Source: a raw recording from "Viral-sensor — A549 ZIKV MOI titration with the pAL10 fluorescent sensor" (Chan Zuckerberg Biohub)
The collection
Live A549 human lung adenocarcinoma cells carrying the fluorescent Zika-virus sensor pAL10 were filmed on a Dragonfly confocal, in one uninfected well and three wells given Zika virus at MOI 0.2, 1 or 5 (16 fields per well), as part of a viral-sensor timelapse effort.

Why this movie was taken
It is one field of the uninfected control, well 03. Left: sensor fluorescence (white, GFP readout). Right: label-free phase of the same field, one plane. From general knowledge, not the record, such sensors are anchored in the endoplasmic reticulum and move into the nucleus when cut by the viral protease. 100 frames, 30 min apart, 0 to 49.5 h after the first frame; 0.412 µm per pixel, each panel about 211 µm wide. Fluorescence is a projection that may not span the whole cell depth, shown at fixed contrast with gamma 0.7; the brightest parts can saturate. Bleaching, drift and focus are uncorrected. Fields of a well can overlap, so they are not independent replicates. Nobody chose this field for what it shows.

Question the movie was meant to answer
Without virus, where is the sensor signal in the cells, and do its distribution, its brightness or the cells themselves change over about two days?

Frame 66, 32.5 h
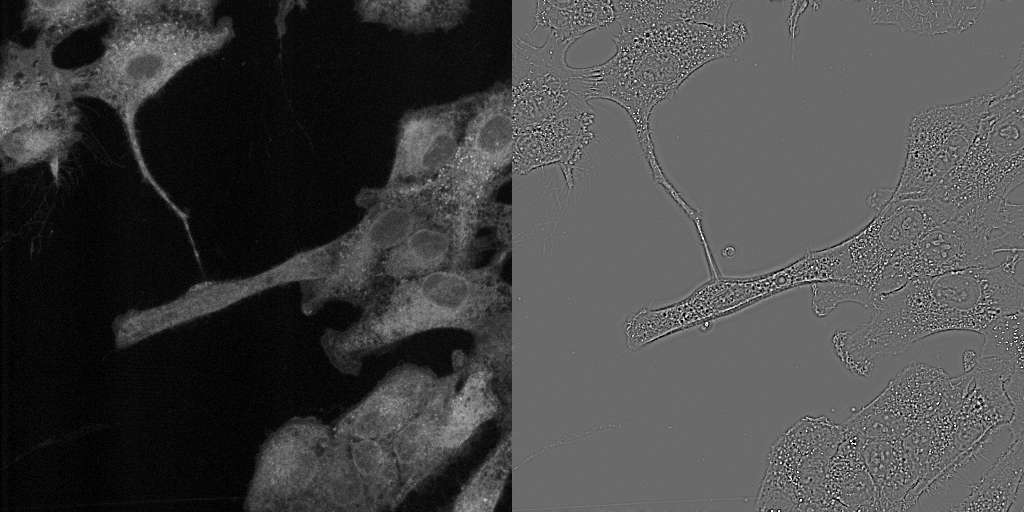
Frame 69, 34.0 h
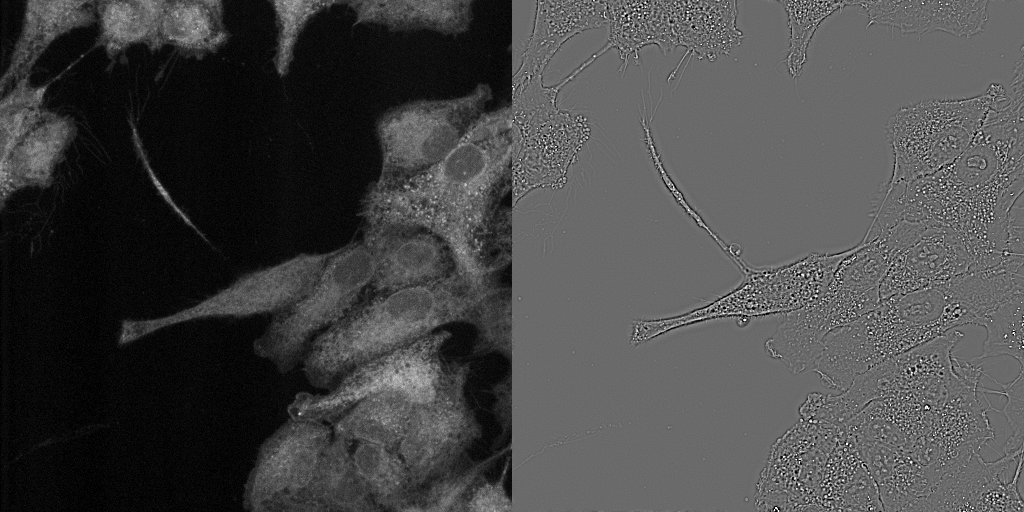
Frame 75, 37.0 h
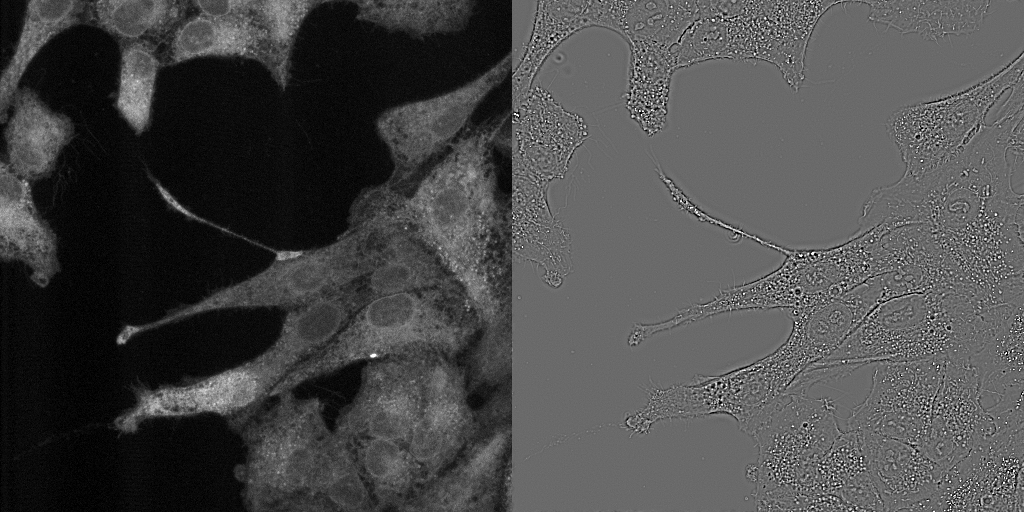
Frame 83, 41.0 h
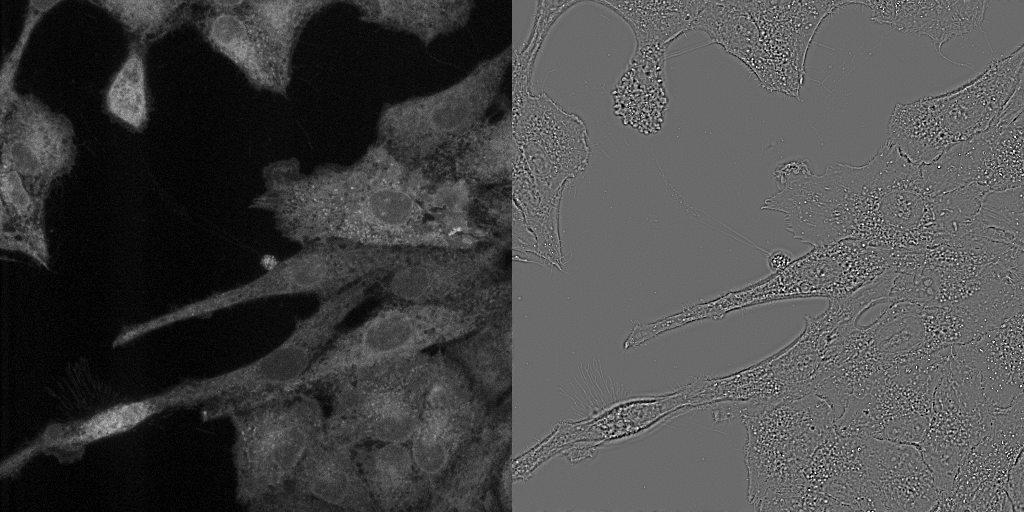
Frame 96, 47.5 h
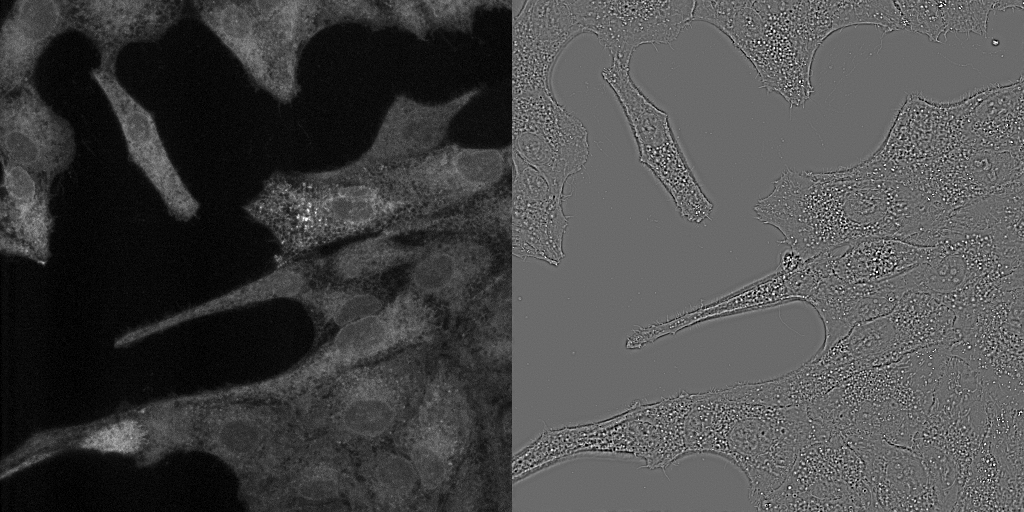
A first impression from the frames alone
One adhesion site holds for about 18 h and is re-occupied after mitosis. From about 31 h to 48 h the tip of this process stays within a few micrometres of one spot, while the cell body retreats into the right group and neighbouring fronts move tens of micrometres. Around division (46-46.5 h) the process shrinks to a thin strand and its thick part pulls back. By 47 h one daughter has refilled the same path to the same endpoint. At 49 h a process from another cell meets that tip. The notes treat these as separate events; together they suggest a persistent adhesion, or a matrix or fibre mark, acting as spatial memory across a division. Integrin adhesions that persist through mitosis and guide respreading are known in other cells. The duration here and the unequal inheritance by one daughter are the unusual parts. The adhesion itself is inferred.

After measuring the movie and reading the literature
A daughter cell re-uses its mother's anchored arm
A lung cancer cell kept the tip of a long arm on one spot for about 15 hours; when it divided the arm shrank to thin threads still reaching that spot, and one daughter refilled it to the same endpoint within an hour, a known behaviour that was seen in only 3 of 6 comparable rounding events.

Tests that would show cause, namely cutting the fibres, marking adhesions and filming every few minutes, cannot be run on these data. What follows is one division seen clearly, with an ordinary explanation.

The tip of the long process stays on one spot between 30.5 and 49.5 h: median 1.2 µm from the site, 34 of 37 usable frames within 2.5 µm, with negligible net drift. Most tips move on within an hour; this was second of 610 tip sites in this field, behind one of 20 h. The hold is long, not unique, and not unbroken: at frame 73 the tip body withdrew about 7 µm, left a fan of fibres and refilled by frame 75.

At 46.0 h the cell rounds and its cytoplasm withdraws 35 µm. The process does not visibly let go. Fine fibres run along the vacated path; at the old tip their phase texture and fluorescence exceed all 54 off-path control boxes in both frames, and fall to background about 5 µm beyond it. Two bodies appear at 46.5 h, and the left daughter, which faces the process, is back at the endpoint by 47.0 h. Tip positions before and after differ by 0.3 µm at two thresholds and 1.6 µm, with large error, at a stricter one. Phase is a single plane and shows the same as the fluorescence projection, so projection did not create it.

The outcome is not a rule. Of 6 rounding events that left a process or long fibres and could be followed in the main and two-to-three neighbouring control fields, 3 were re-occupied (main) and 3 were not, one of the latter not proven mitotic. Fibres therefore permit return but do not ensure it. These fields share one well.

The best account is retraction-fibre memory. Ganguli et al. state that daughters respread along integrin-tethered retraction fibres to re-occupy the mother's footprint, and that this fails more often under oncogenic Ras (PMC7614879). Retained protrusions in division (PMC4872764) and migration footprints (PMC8257581) are also in print. The record has no paper and says nothing on this.

Untested: one adhesion lasting the whole time, integrins as the anchor, and a matrix patch at the site. One hint of endpoint control, a non-dividing cell that overshot its old tip, is a single comparison. What remains new is a well-resolved single example, with no link to virus or sensor.

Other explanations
1. A single molecular adhesion lasting 16-18 h: position fits, but no marker, 30 min sampling, and the tip body withdrew at frame 73. About 0.12; compatible with the main explanation.
2. Substrate defect or sticky matrix patch: no large particle seen at the site, but specks and invisible protein patches cannot be excluded; a neighbour meeting the tip at 49 h would fit. About 0.1.
3. Matrix footprint alone: fibres are visible so it is not needed, but a contribution is untested. About 0.1.
4. Tension balance as the cluster pulls on a tethered arm: fits the taut shape and works with the tether; does not explain the return.
5. Chance re-extension: one division only, and 3 of 6 events did not return, so chance deserves some weight; but a followed trail of fibres and a matching endpoint make it unlikely. A non-dividing cell re-extending along its trail ran past its old tip, n = 1. About 0.05.
6. Drift, projection or tracking artefact: about 0.01. Drift is far smaller than the 27-35 µm excursion, and the empty path is seen in the single-plane phase as well as in the projection.
Rivals 1, 3 and 4 can hold together with the main explanation.

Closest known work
Nearest: PMC7614879 (opened; Ganguli et al. 2023, MCF10A). States that retraction fibres give mitotic cells a memory of interphase shape, that daughters respread along them to re-occupy the mother's footprint, and that the fibres are tethered at their tips by modified integrin structures; it cites Cramer & Mitchison 1993, Dix 2018, Lock 2018 and Mali 2010 (those not opened). It also reports asymmetric respreading, fibre severing and escape from the footprint with oncogenic HRas, which resembles our 3 of 6 non-returns. Differs: cell line; no single tip followed for hours before division. What is left as new: only the long hold of one tip followed by an endpoint match, n = 1.
PMC4872764 (opened): retraction-fibre memory on 2D, and 3T3 cells in fibrin keeping long protrusions while the body rounds. Differs: 3D gels, no endpoint return.
PMC7619237 (opened): isomorphic division with unequal daughters. Differs: here the process empties and the body rounds.
PMC8257581 (opened): MDCK cells leave long-lived footprints guiding later movement. Same: spatial memory; differs: independent of mitosis.
PMC10431708 (abstract only): beta5-integrin-anchored fibroblast tracks guide cancer cells. PMC7521479 and PMC4910015 (abstracts only): adhesion and retraction-fibre cues for spindle orientation.

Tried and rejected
Stage drift as cause (rejected). Full detachment before re-extension (rejected: fibre signal above all off-path controls). A visible large particle at the site (none). Mitosis as the special trigger (weakened by frame 73). A general rule of return (not supported: 3 of 6). A 0.3 µm precision claim (weakened: 1.6 µm at a stricter threshold). The first automatic tip picker failed in frames 82-83, 93-94 and 97-98 by choosing other cells and was replaced. Recovery fraction over all mitoses not measured, because neighbours crowd the vacated areas. A search for Mali 2010 did not return it.

